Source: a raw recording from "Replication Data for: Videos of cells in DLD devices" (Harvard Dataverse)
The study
The authors run human MDA-MB-231 breast cancer cells in suspension through a deterministic lateral displacement (DLD) device, a post array that sorts flowing particles by size. The device drawing is marked 'DC 16UM', inferred to mean a 16 µm critical diameter. The videos cover the array entrance, the array exit and the outlet reservoirs.

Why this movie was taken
Video 3 records the large-, small- and intermediate-cell outlet reservoirs (fields 1, 2 and 3). These are different places, not replicates, and may not be simultaneous. This file is field 3, the intermediate-cell outlet reservoir. Greyscale, transmitted light (inferred); no label is recorded. Cells are dots a few pixels wide; large dark shapes are the reservoir wall or probably debris or bubbles. The channel is inferred to enter from the left. Illumination is uneven. Scale about 6.5 µm per pixel, inferred from a neighbouring panel. 200 frames cover 0 to 10 s of playback; the real frame interval, duration and flow rate are unknown. No treatment or stimulus is recorded. The source is compressed video, with repeated frames removed; the outlet name and field number are the authors' overlays.

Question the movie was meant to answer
Do cells appear in the intermediate-cell outlet reservoir, and how do their number, position and movement behave over the recording?

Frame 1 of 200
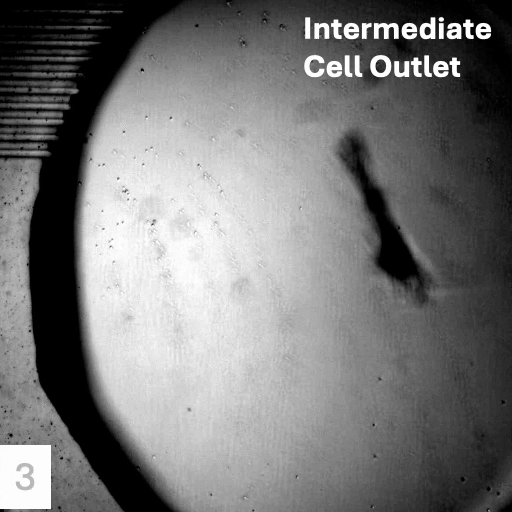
The reservoir already holds MDA-MB-231 cells, so some of the population has been directed into the intermediate outlet. These breast cancer cells normally adhere and spread, but detached cells round up as cortical actomyosin tension pulls in their surface, giving the post array a near-spherical body to sort. In DLD generally, cells above the critical diameter, inferred here as 16 µm, are bumped sideways at each post, while smaller ones zigzag along with the flow. Reported diameters for suspended MDA-MB-231 cells lie around that value, so one culture could be split by the array. Cells near the cutoff, or soft enough to squeeze and behave as smaller, would probably take intermediate paths.

The movie asks whether cells reach this outlet and how they then move and accumulate. Dozens of dots, probably mostly single cells, gather in the half of the reservoir nearest the inferred inlet, with a few tight groups that could be clumps or chance overlaps. Some look dark and others bright, probably because they lie at different depths. Several form slanting files leading away from the wall, suggesting that they follow streamlines, though one frame cannot separate drifting cells from settled ones. At a few pixels each, neither their size nor their viability can be judged.

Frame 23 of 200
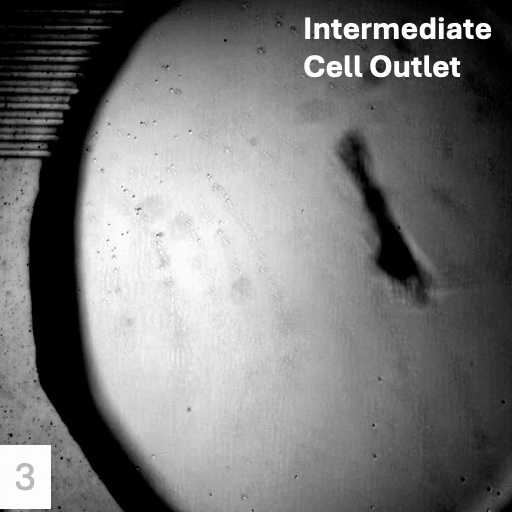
New MDA-MB-231 cells are still entering the intermediate outlet, so part of the population keeps being sorted along this route. Several dark cells emerge from the wall near the parallel channels and join those already inside, raising the count in this inlet-side region.

The cells are being carried, not crawling: neighbours move together, away from the wall and deeper into the reservoir. A leading cell near the entry covers about 55 pixels, roughly 0.35 mm at the inferred scale, and slows from nearly 5 to 2 pixels per frame, while cells in the older files shift about 10 to 25 pixels and those farther in barely move. Neighbours on one path also close up, their gaps typically shrinking by about a quarter. This is the pattern expected where a narrow stream spreads into a wide chamber and loses speed, and it supports the streamline reading of the files. Slowing would give cells time to settle, and entrants losing their dark look may be changing depth. A few dots far from the inlet stay fixed, so they are probably settled cells or debris.

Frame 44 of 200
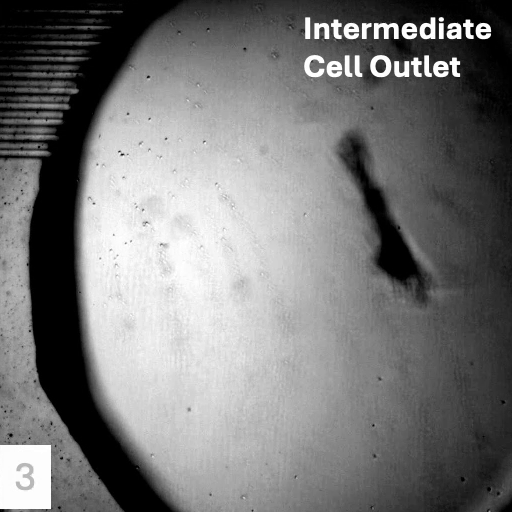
Sorted MDA-MB-231 cells keep arriving in small batches along a broad arc of the wall. Dark cells first emerge beside the lower channels and farther down, and a later batch appears higher up. At any one place the cells move at the same speed throughout, so the flow is steady rather than pulsing; the bunching therefore probably reflects uneven spacing of suspended cells upstream, with the wall hiding exactly where they enter.

The new arrivals slow steadily: one drops from roughly 5 to 2 pixels per frame, which supports the idea that the stream loses speed as it spreads. Direction now adds to that picture. Upper cells travel mainly inward, whereas those lower down turn to run more nearly parallel to the wall, so the cells trace a curving flow.

One tight set of dark cells draws closer together as it slows. Followers catching up with slower leaders could explain this without adhesion, although a loose clump remains possible. Far from the inlet, several dots have still not moved, in keeping with settled cells or debris.

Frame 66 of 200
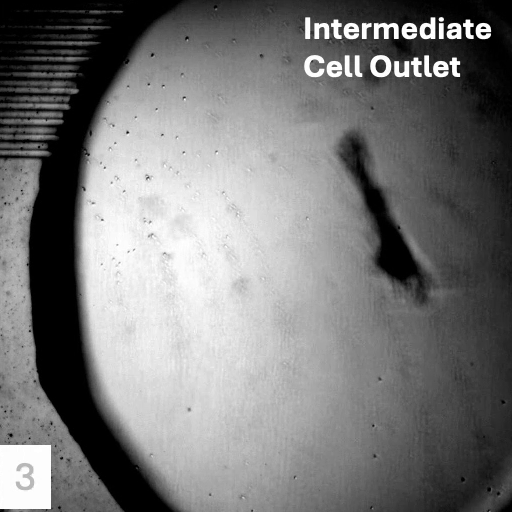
Delivery of MDA-MB-231 cells to the intermediate outlet continues and looks stronger, with dark cells emerging along more of the inlet-side wall, including higher up beside the channels. The suspension still arrives unevenly, and new cells now fill the gap behind the earlier arrivals.

Drag in a spreading, slowing stream explains their motion. One upper cell falls from about 3.5 to 2 pixels per frame, while cells in the oldest files advance only about 7 to 15 pixels over the whole interval. Along shared paths followers travel farther than leaders, and their gaps typically shrink by about a quarter, so cells can crowd together without attraction or adhesion. The tight dark group, however, stays compact over about 40 pixels, leaving a loose clump possible.

Several entrants fade from dark to pale as they slow. Sinking into slower fluid near the floor could contribute, but depth is not measured.

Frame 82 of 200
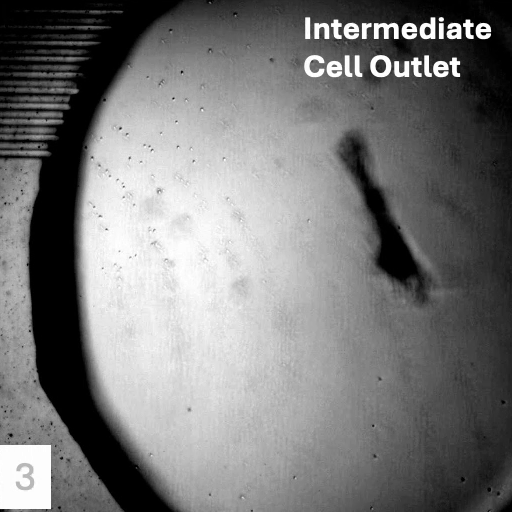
MDA-MB-231 cells keep entering the intermediate outlet, and one batch now shows how the slanting files arise. Cells crowded at the wall beside the lowest channels at frame 66 are strung out by now into a line of about half a dozen, one behind another along a shared path. This directly supports the idea that the files trace streamlines fed by cells leaving the same place in succession. More dark cells emerge beside the upper channels, so delivery goes on, though in small, uneven groups.

Higher up, an entrant slows from about 3.5 to 2 pixels per frame, and neighbours on shared paths close up by about a fifth, again as expected if followers catch up in decelerating fluid. The tight dark group moves another 15 to 20 pixels and blurs into one spot whose cells can no longer be told apart. It has not come apart, so a loose clump remains possible, but cell-cell adhesion is not demonstrated. Older files deeper inside creep at under 1 pixel per frame, so cells probably accumulate where drag can no longer carry them far.

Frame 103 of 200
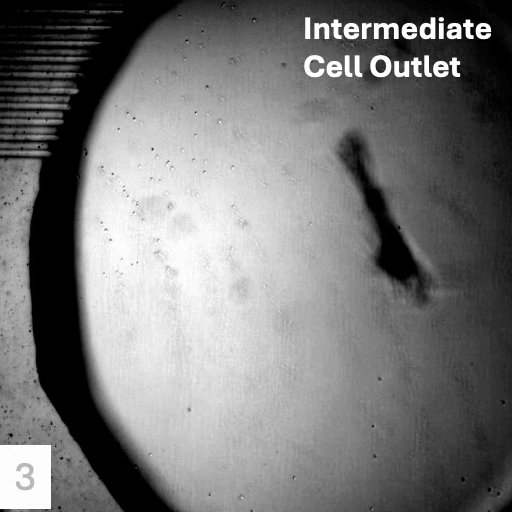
MDA-MB-231 cells continue to be fed into the intermediate outlet in small groups, and their files now shorten as they move inward. A dark pair leaves the wall beside the lowest channels around frame 91, following the path of the earlier line, and another small batch emerges higher up a few frames later. In the line below the channels, trailing cells advance about 45 pixels while the leaders cover only about 25, so the cells close up. A second file nearer the wall shortens similarly, and one dark cell higher up slows from roughly 2 to 1.4 pixels per frame. Decelerating fluid is therefore enough to concentrate the cells.

A compact trio travels about 27 pixels without separating. MDA-MB-231 cells lack classical cadherins (PMC2656544), so strong cell-cell junctions are unlikely; neighbours sharing a streamline would also stay together, so compactness is only weak evidence for a clump. Far from the inlet, several dots remain fixed, but a few near the lower edge have crept 3 to 4 pixels toward the inlet-side wall since the start, so not all of them are settled.

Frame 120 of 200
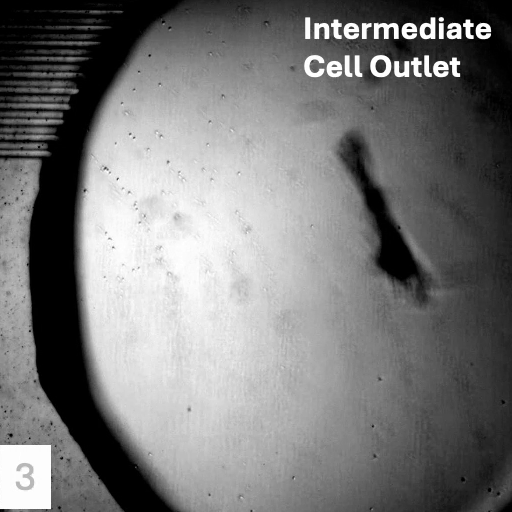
MDA-MB-231 cells are now entering this outlet along almost the whole visible inlet-side wall, so intermediate-path sorting is still delivering cells, and in tighter bunches. Dark cells leave the wall high up beside the upper channels, and single cells appear lower down. Around frame 111 a compact knot of several cells emerges near the lowest channels.

The knot joins a path already in use. A cell that left the wall just ahead of it slows from about 3 to 1.6 pixels per frame, while the knot, still at about 2.5 to 3, closes their gap by roughly a third. This shows a file being refilled from behind as fluid decelerates. Older cells deeper inside still advance under 1 pixel per frame.

The knot stays compact on leaving the wall, so it was probably grouped before entering, by loose attachment or shared spacing. A thin line about 20 pixels long, roughly 0.14 mm at the inferred scale, runs back from it toward the wall and travels with it; this may be a strand, such as DNA from damaged cells or a fibre, or merely fine particles on one streamline.

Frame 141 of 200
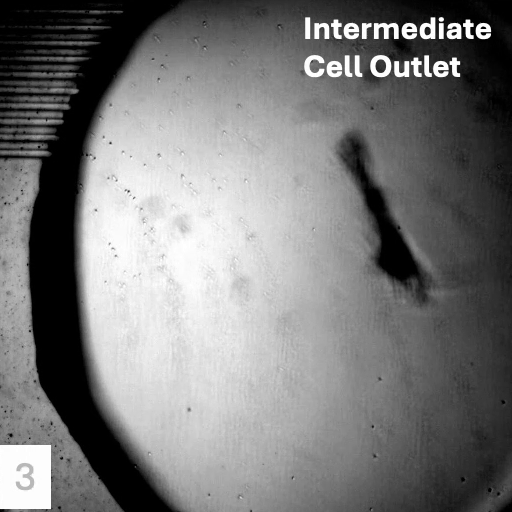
MDA-MB-231 cells are still being delivered to the intermediate outlet, and one file keeps being fed and compressed from behind. The compact knot slows from about 2 to just over 1 pixel per frame, closing its gap to the cell ahead by more than 40 percent. Around frame 123 a further small group leaves the wall on the same path. It slows from about 3 to 1.5 and gains on the knot by about a third. By now another batch is emerging beside the lowest channels.

Distance from the entry is not the whole story, which refines my earlier picture. A dark cell hugging the wall below this file creeps at about 1 pixel per frame, slower than the new group just inside the wall, so it probably sits at the edge of the stream or in slower fluid near a surface.

The followers fade to pale while the knot stays dark, perhaps reflecting different depths. The faint line behind the knot ran toward these followers, but a strand remains unproven. Older cells deeper inside hardly advance.

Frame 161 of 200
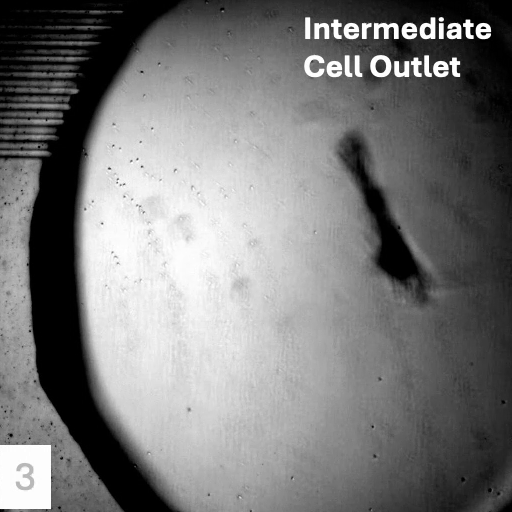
MDA-MB-231 cells keep arriving in the intermediate outlet, and the same path of decelerating fluid now carries a queue of successive batches. The group that was leaving the wall beside the lowest channels at frame 141 slows from about 3 to 1.5 pixels per frame, while the knot ahead creeps at about 1, so their separation falls by roughly 40 percent. A single dark cell leaves the wall around frame 151 and gains on that group in turn. Higher up, another small cluster moves inward and a few new cells appear, so delivery is still uneven.

Cells nearer the lower wall barely advance: one small group moves under half a pixel per frame, yet loses little of its darkness. Most entrants do fade as they travel, so slowing alone does not set the fade; differing depth relative to focus is a likelier cause, though unmeasured. Because drag alone can pack followers behind leaders, this crowding gives no evidence of adhesion. Far from the inlet, most dots remain fixed, and the incoming cells have not spread that far.

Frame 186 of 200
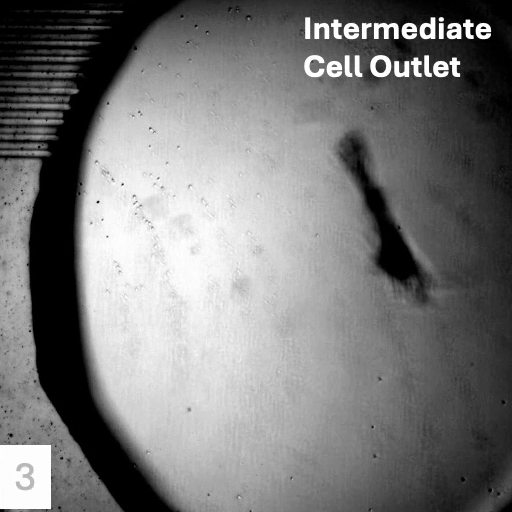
MDA-MB-231 cells keep arriving in the intermediate outlet, and delivery strengthens, most of all beside the upper channels. Lower down that stretch of wall, a dark pair leaves around frame 165 and slows from about 4.5 to 1.7 pixels per frame; a single cell that follows it closes their gap by more than half. Another small batch then takes nearly the same route, so queues fed by decelerating flow form there too.

Near the lowest channels, a dense cluster of several cells emerges around frame 169 behind a single cell. It does not hold together. Its front cells close their gap to that single cell by over 40 percent, while the bulk, at about 1.5 pixels per frame, barely gains, so the cluster is drawn out along the path and its rear pales. Its members probably ride at different depths and speeds, which argues against tight attachment. Ahead of them, earlier batches have closed into an almost continuous line.

A very dark cell also enters below the channels around frame 168 and stays dark as it slows. The lowest-lying small group, nearly stalled, now looks paler, perhaps by slow sinking, although depth is unmeasured. The crowd remains on the inlet side.

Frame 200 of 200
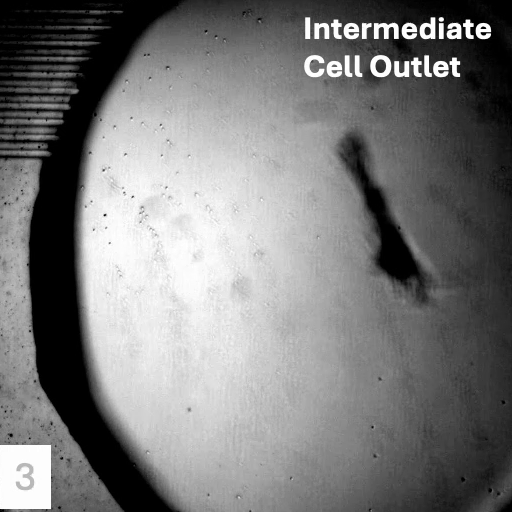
MDA-MB-231 cells are still being sorted into the intermediate outlet as the movie ends, arriving one or two at a time along nearly the whole channel-side wall, from the upper channels to just below the lowest. Beside the upper channels one entrant slows from about 3 to 2 pixels per frame and closes its gap to the cell ahead by roughly a third, as decelerating fluid would produce.

Beside the lowest channels, a new close pair emerges around frame 190 and takes up the path behind the dense cluster. The front of the cluster and the single cell ahead both move at little over 1 pixel per frame, so their spacing nearly holds, while the rest lags and spreads into a pale streak, as cells at different depths in one stream would.

Over the recording, cells arrive in uneven batches, ride steady, curving streamlines and crowd on the inlet side. Many distant dots stay fixed, but several near the lower edge creep 3 to 8 pixels toward the inlet-side wall, perhaps in a weak return flow. Drag explains this without crawling or adhesion. Cells clearly reach this outlet, but their size, viability and sorting purity remain unresolved.

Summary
Detached MDA-MB-231 cells are probably rounded by cortical tension, and the post array displaces them according to effective size, which deformation can reduce. The array itself is out of view; this movie shows where one sorted fraction ends up. Dozens of cells are already present at frame 1 (0 s of playback). New ones leave the inlet-side wall in uneven batches throughout, most often between frames 44 and 66, 120 and 141, and 161 and 186, and still along nearly the whole channel-side wall at frame 200 (10 s).

The stream slows as it spreads: entrants fall from roughly 3–5 to 1–2 pixels per frame within about 20 frames, while older cells deeper inside creep at under 1. At any one place the speed stays constant within a few percent, so the batches reflect how cells are spaced in the feed, not pulses of flow. Cells leaving the same place string into curved files (frame 82, about 4.1 s), which shorten as followers catch up (frame 103, about 5.1 s). A compact knot enters near frame 111 (about 5.5 s), and successive batches queue behind it by frame 161 (about 8 s). Drag explains this without crawling.

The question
The movie answers it partly. Cells clearly appear in this outlet at frame 1, and continuing entry is visible at frames 66, 120, 161 and 200. Movement is also clear: cells go inward and curve along the lower wall, slowing and bunching (frames 66–103 and 141–161). They stay concentrated on the inlet side through frame 200.

Number is less certain. Well over a hundred entries can be followed from the wall, yet the moving cells that can be tracked at once stay near 75–90 from start to end. Cells lose about half their contrast within some 45 frames of entering, so older ones drop out of view and net accumulation is not established. Real rates are unavailable because the frame interval is unknown. Cell diameter, viability and sorting purity cannot be judged from dots a few pixels wide.

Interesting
1. Groups of cells behave differently. The knot entering near frame 111 stays compact, with a thin line behind it from about frame 115 to 126, whereas the cluster entering near frame 169 is drawn out along its path. The knot could be a loose aggregate, perhaps joined by DNA from damaged cells, and aggregates may sort differently from single cells. Confidence is low, since shared streamlines could also hold cells together, and these cells lack classical cadherins (PMC2656544). High-magnification imaging with a DNA dye, with and without DNase, would test this.

2. Most entrants turn from dark to pale as they travel, though a nearly stalled group by the lower wall stayed dark longer. The change is clear, but sinking as its cause is a guess. Focus stacks, or density-matched medium, would separate sedimentation from optical effects.

3. Not all distant dots are fixed. Between frames 1 and 200, several near the lower edge creep steadily 3–8 pixels (about 20–50 µm) toward the inlet-side wall, while others stay put. A weak return flow could carry suspended cells past settled ones; in the small-cell outlet reservoir of the same dataset, cells likewise curve back toward the inlet side. The drift is fairly certain, its cause and the dots' identity are not. Tracer beads and stopping the flow would test it.

